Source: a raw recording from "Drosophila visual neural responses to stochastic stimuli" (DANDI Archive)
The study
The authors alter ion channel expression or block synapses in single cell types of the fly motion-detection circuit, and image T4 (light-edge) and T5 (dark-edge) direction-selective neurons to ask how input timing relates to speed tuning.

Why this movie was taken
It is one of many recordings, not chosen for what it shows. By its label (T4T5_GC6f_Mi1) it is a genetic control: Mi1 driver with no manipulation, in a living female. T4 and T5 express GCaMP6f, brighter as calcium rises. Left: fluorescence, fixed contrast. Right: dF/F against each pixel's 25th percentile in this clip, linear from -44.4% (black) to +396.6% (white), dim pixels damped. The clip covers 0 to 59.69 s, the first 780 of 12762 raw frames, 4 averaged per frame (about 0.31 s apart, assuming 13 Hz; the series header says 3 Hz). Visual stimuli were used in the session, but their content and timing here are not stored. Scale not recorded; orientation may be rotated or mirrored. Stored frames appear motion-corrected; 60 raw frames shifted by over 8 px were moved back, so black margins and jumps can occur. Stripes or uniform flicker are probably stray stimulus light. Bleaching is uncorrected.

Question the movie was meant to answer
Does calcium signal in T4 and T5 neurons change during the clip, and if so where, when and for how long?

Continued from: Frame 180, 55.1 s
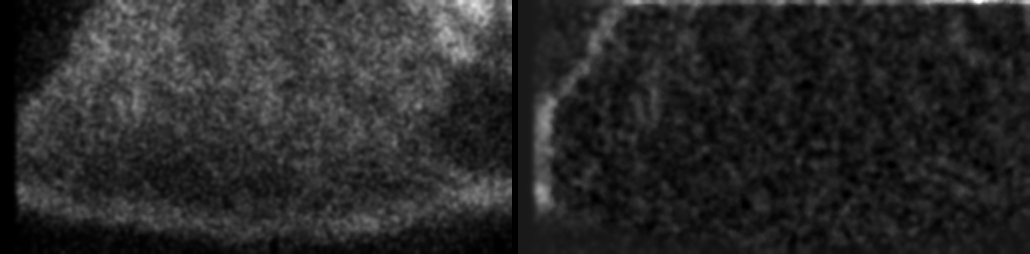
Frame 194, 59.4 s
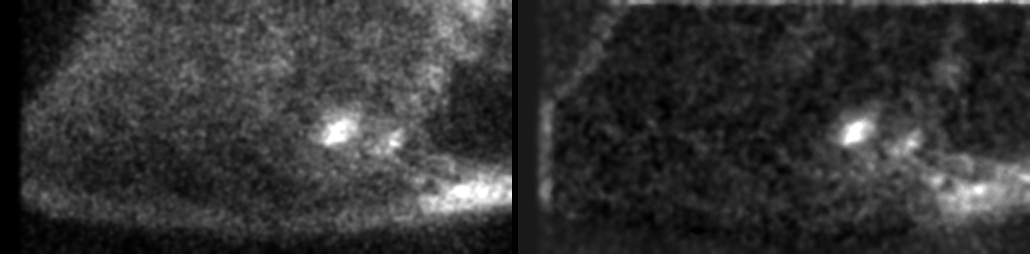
T4/T5 processes end their quiet spell with a strong rise in calcium in both compartments, as background light begins to climb again. Both are near baseline at 57.8 s. From 58.2 s a compact inner core and the stretch of band beneath the dark gap become active, with a thin strand between them, and both hold their places to 58.8 s, so drive is building in the same columns.

At 59.1 s the pattern changes. The core dims, a new strong spot appears nearer the gap, and the band is active out to the edge of the imaged field on the gap side. By 59.4 s the core is stronger than ever beside the dimmer new spot, and the band is much brighter. Tissue movement is small. This is probably a new wave entering at the gap, on top of the local response. The active band and rising light suggest a bright edge driving T4.

By 59.4 s a beaded, branching set of neurites spans most of the distance to the band. This again supports neighbouring cells linking the compartments, although gaps remain. A patch along the gap-facing margin is weakly active too.

The faint strands at 55.1 s moved with the tissue, became a slightly clearer spot at 55.7 s and were gone by 56.6 s, so they were probably a brief, weak response.

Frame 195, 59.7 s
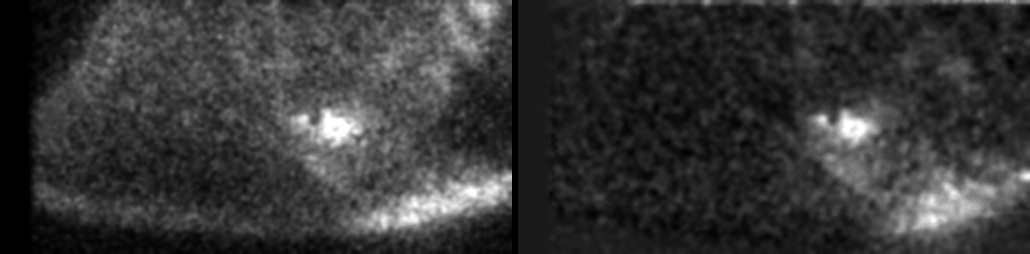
T4/T5 activity now moves away from the dark gap in both compartments, so a new wave is under way in the direction of the first two. In the labelled band, calcium spreads well past its previous limit to a new stretch, while the gap-side part is weaker. The inner core broadens and gains a small bright spot on its far side, as the second spot nearer the gap disappears. It lies on the track used by the first two waves, not the reversed ones, which suggests the same lobula plate layer and preferred direction. The tissue slips the opposite way, toward the gap, so displacement cannot carry this advance, though a focal change could alter the shapes.

The beaded neurites nearer the gap give way to a faint, diffuse oblique path from beneath the core to the new band stretch. This fits neighbouring cells taking turns as drive crosses successive retinotopic columns. The tapering margin strip is quiet, as in the other waves that included the band. The clip ends mid-response, so the extent and duration of this response are unknown.

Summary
T4 and T5 neurons compare differently timed columnar inputs to signal the direction of moving bright and dark edges. When drive depolarises them, calcium enters and GCaMP6f brightens. Here the cells rested at low calcium, interrupted by local responses and by retinotopic waves about every 11 to 12 s.

A response already under way at 0.0 s, in the gap-side band and an inner streak, ended by about 1.5 s. From 11.1 to 13.8 s activity swept away from the dark gap in band and inner neuropil together. From 22.8 to about 25.5 s a second wave went the same way through the inner neuropil and a strip along the tapering margin, with only weak, stationary band signal. From 32.6 to 35.4 s a wave ran toward the gap in band and inner neuropil. From 44.9 to 48.3 s another ran toward the gap in inner neuropil and margin strip, with the band silent. The next wave away from the gap, with the band, was starting at 59.1 s. Between waves, single sites responded without travelling, mainly in the band (3.7 to 7.5, 9.2 to 10.8, 16.6 to about 21, 26 to 27.5, 28 to 32 and 39.4 to 41.5 s), with an inner cluster at 28 to 32 s.

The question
Yes: T4/T5 calcium clearly and repeatedly changes, so the movie answers most of the question. The labelled band, inner neuropil, margin strip, fine neurites between them and a spot beside the bright body all respond. In the two complete band waves, one place stays above half its peak for about 0.6 to 1.1 s, and each wave crosses the view in under three seconds. Stationary responses last longer, about 1.5 to 3.5 s. The advances are far larger than tissue drift and sometimes run against it, so displacement is not the main cause.

Stimulus content is not stored, but background light outside the tissue rises during the waves at 11, 33 and 59 s and falls during those at 23 and 46 s, as in other control recordings at the same times. It is probably stray display light, so the waves probably follow bright and dark edges. Which lobula plate layers respond, the true edge speed and speed tuning cannot be determined.

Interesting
1. Band and margin strip take turns: the band sweeps when light rises, the strip when it falls, and the inner neuropil sweeps both times. The band is probably medulla layer 10 with T4 dendrites, the strip lobula layer 1 with T5 dendrites, and the inner neuropil the lobula plate with terminals of both. Alternation: confident; naming: fairly confident, as no anatomical marker is present. Test: T4-only and T5-only GCaMP with logged edges.

2. Inner activity follows one track in waves away from the gap and a parallel, displaced track in waves toward it, whether light rises or falls. These are probably lobula plate layers tuned to opposite directions, each shared by T4 and T5. The band, by contrast, responds over the same stretches in both directions, as expected where dendrites of differently tuned subtypes intermingle. Separation: confident; explanation: fairly confident. Test: subtype-specific GCaMP lines.

3. Stationary responses between waves last longer and occur while background light is nearly steady or only slowly changing. They could be spontaneous activity, responses to local stimulus features, or slow drive to a few columns. I cannot choose between them. Test: repeat the recording in darkness and compare sites across repeats.

